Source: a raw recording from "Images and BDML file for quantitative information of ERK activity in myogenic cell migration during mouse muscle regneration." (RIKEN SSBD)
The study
Hindlimb muscle of live mice was injured with cardiotoxin and imaged by two-photon microscopy. At 3 days after injury, mice were imaged before and after injection of DMSO, a MEK inhibitor or a CDK inhibitor, in a collection about ERK activity and myogenic cell migration.

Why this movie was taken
It is one of many recordings, an after-injection session in an R26R-EKAREV/Pax7-CreERT2 mouse given the MEK inhibitor PD0325901 (5 mg/kg, per the file name). Time since injection is unknown; the injection is not in the movie. Green: nuclei of Pax7-lineage myogenic cells with EKAREV-NLS; CFP and FRET are summed, so brightness does not report ERK activity. Magenta: tdKeima in non-recombined cells, mainly myofibres. Channel identities are inferred; autofluorescence and bleed-through are possible. Three frames at 0, 5 and 10 min, excerpted from a longer session; 0.994 µm per pixel. Each projects a 90 µm z-stack (green maximum, magenta mean). Sideways drift was removed; depth drift and tissue deformation remain, so nuclei can fade, appear or shift together.

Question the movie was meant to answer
How do the positions and shapes of myogenic nuclei change, if at all, over minutes in injured muscle after MEK inhibitor injection?

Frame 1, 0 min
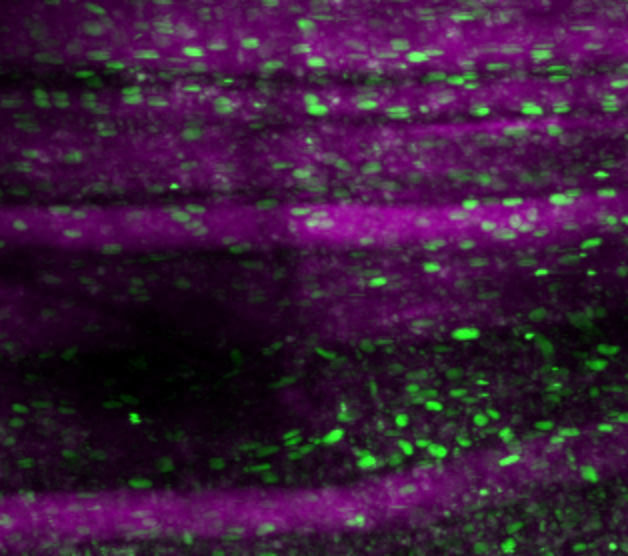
This is mouse hindlimb muscle three days after cardiotoxin, which lyses myofibres but usually spares the satellite cells and much of the basement membrane. In regenerating muscle generally, Pax7-positive satellite cells activate, proliferate, migrate along the remnant fibre sheaths and later fuse into new fibres. ERK signalling, driven by growth factors through MEK, supports cell-cycle entry and motility. PD0325901 blocks MEK, so this session asks whether myogenic nuclei still move or change shape with that input reduced. The summed EKAREV signal marks where the nuclei are, not how active ERK is.

The tissue looks unevenly damaged. Two sharply bordered tdKeima-rich bands, about 30 to 45 µm wide, are probably surviving myofibres, and between them lies a tdKeima-poor territory, probably where fibres were lost. Half of that territory is less certain, because both signals dim abruptly there along a line that cuts straight across the fibres, so poor light collection must contribute. Most Pax7-lineage nuclei are oval and lie parallel to the fibres, as expected for cells confined along fibres or their sheaths. In the better-lit part of the depleted territory, a crowded group includes rounder and obliquely oriented nuclei, suggesting looser guidance there.

Stacked nuclear pairs along the upper fibres need not be daughters of recent divisions: neighbour after neighbour is paired in the same direction, 5 to 8 µm apart, so the tissue probably moved during the stack and doubled them. Nuclei overlying the bands could belong to satellite cells on the surface or to fused myonuclei; the projection cannot separate these. Elongation alone does not show migration, so this frame provides only the starting positions.

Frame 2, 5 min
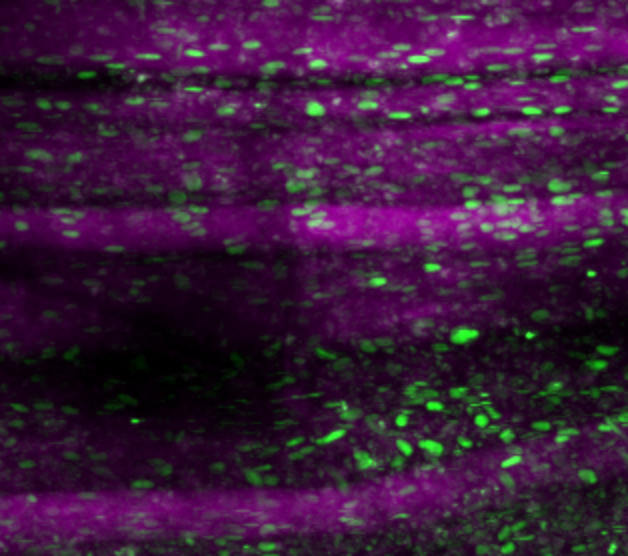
Most myogenic cells hold their places over these five minutes. Nuclei that can be matched, about four in five, differ from their neighbours' drift by a median of only 1.5 µm. In the crowded, fibre-depleted territory, the rounder and obliquely oriented nuclei keep nearly the same spacing and tilt, and no shared direction of travel emerges beyond drift of the whole tissue. Wild-type muscle progenitors in another live-imaging study averaged 28.5 µm per hour (PMC12917047), so even motile cells might shift only 2 to 3 µm here. The stillness cannot be credited to MEK inhibition: injured muscle recorded before injection in two other mice usually shows similar steps.

A few nuclei do look different. Two neighbours in the crowded group now form one broad profile, and the large bright nucleus above the group has become wider and irregular. Overlap with nuclei at other depths is the likelier cause than fusion or division, because elsewhere whole groups change together. The stacked pairs along the upper fibres collapse into single, thinner nuclei, as expected if tissue motion had doubled them, while extra nuclei, some broad and blurred, appear over the upper tdKeima-rich band. A dim curved profile near the large nucleus disappears as well. The surviving fibres themselves stay intact.

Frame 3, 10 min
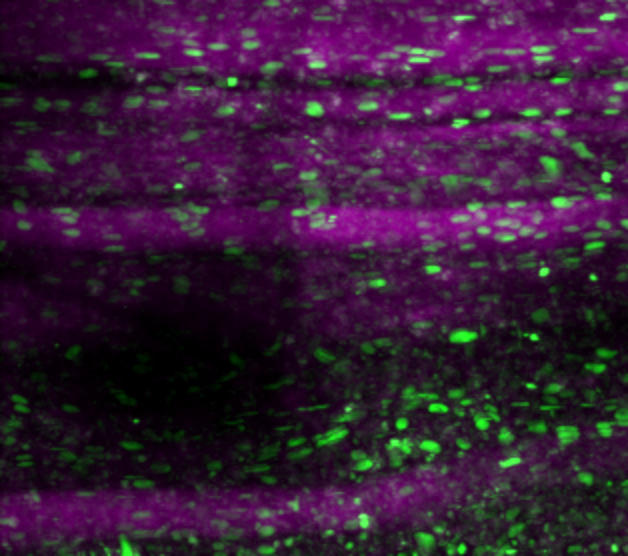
Most myogenic cells still hold their places. Matched nuclei again depart from their neighbours' drift by a median under 2 µm, and the rows along the fibres stay aligned, so this population shows no coordinated migration over ten minutes. Over the upper tdKeima-rich fibre the broad blurred profiles have gone, while several nuclei first seen there at 5 min remain. The large bright nucleus that had turned irregular is nearly a smooth oval again, which supports overlap or depth rather than fusion or division. The two neighbours that had joined are now a single oval of about one nucleus's size. One may have slipped beneath the other or out of the sampled depth; fusion of nuclei is not needed.

Above that fibre, two large oblique profiles, one curved, appear where none were distinct before, with no path leading to them. Compact bright bodies also stand out, but several occupy spots that were already bright at 0 min and faint at 5 min, so these are probably stationary objects passing in and out of view; a few others are new. Some could be autofluorescent macrophages, since inflammatory cells peak around day three after acute muscle injury (PMC12898513). Near the lower fibre, neighbouring nuclei are cut into stacked slices together, which means the muscle jerked while the stack was taken. In the crowded group, one oblique nucleus gives way to a patchy cluster; the same motion, overlap or nuclear breakdown could explain it.

The general stillness is compatible with MEK inhibition, but ten minutes without this mouse's pre-injection recording cannot attribute it to the drug.

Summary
After cardiotoxin destroys myofibres, Pax7-positive satellite cells generally activate, divide, migrate along remnant sheaths and fuse into new fibres. MEK-ERK signalling supports cell-cycle entry and motility, and PD0325901 blocks MEK. At 0 min, two tdKeima-rich bands, probably surviving fibres, flank a depleted territory, half of which also lies where both signals dim abruptly. Most Pax7-lineage nuclei are oval and lie along the fibre axis, but a crowded group in the depleted territory includes rounder and oblique nuclei. Stacked pairs along the upper fibres are probably doubled by tissue motion.

By 5 min, most recognisable nuclei keep their positions and orientations, and the stacked pairs have become single. Two neighbours in the crowded group form one broad profile, the large bright nucleus above them becomes irregular, and more nuclei appear over the upper fibre. By 10 min that large nucleus is nearly a smooth oval again and the joined neighbours are a single nucleus-sized oval. An oblique nucleus in the group has given way to a patchy cluster, oblique profiles appear without visible paths, and compact bodies appear, several at spots already bright at 0 min. Nuclei near the lower fibre are sliced together. Because groups change together, tissue motion, shifting depth or overlap explains most differences better than migration, fusion or division. The bands persist throughout.

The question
The movie answers this partly. Across 0, 5 and 10 min, about four in five nuclei can be matched from frame to frame; they depart from their neighbours' drift by a median of 1.5 to 1.7 µm per step, and rows along the fibres keep their order. No shared direction of travel appears. Several shapes differ at 5 min, but the large nucleus nearly recovers its oval outline by 10 min, which argues against lasting remodelling; the joined pair does not separate again, and the patchy cluster at 10 min remains unexplained. Tissue motion and depth drift prevent confident tracking of nuclei that appear or vanish, and wild-type progenitors averaging 28.5 µm per hour (PMC12917047) would move only about 5 µm in this time. Injured muscle of two other mice recorded before injection usually shows similar steps, so nothing here distinguishes the treated muscle. Without this mouse's own pre-injection recording, the stillness cannot be attributed to MEK inhibition, and summed CFP and FRET cannot confirm that ERK activity fell.

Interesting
First, Pax7-lineage nuclei crowd over one stretch of the upper tdKeima-rich fibre in all three frames. They could be satellite-cell progeny gathered on a surviving fibre, or nuclei already fused into it. The crowding is fairly certain, its meaning is not. Separate z-planes with laminin and dystrophin staining would place each nucleus inside or outside the fibre membrane.

Second, nuclear orientation is more varied in the crowded, depleted territory: a third to over half of the few measurable elongated nuclei tilt more than 25° from the fibre axis, against 6% or fewer along the bands and upper rows. Missing or disrupted sheaths may remove guidance; I am moderately confident of the difference, less of the cause. Second-harmonic imaging of collagen, laminin staining and three-dimensional orientation measurements would test this.

Third, an oblique nucleus at 5 min is replaced by a patchy cluster at 10 min. Nuclear breakdown or engulfment by a phagocyte is possible, but overlap or tissue motion during the stack is equally plausible, so confidence is low. Faster z-stacks with a caspase reporter and labelled macrophages would distinguish these.

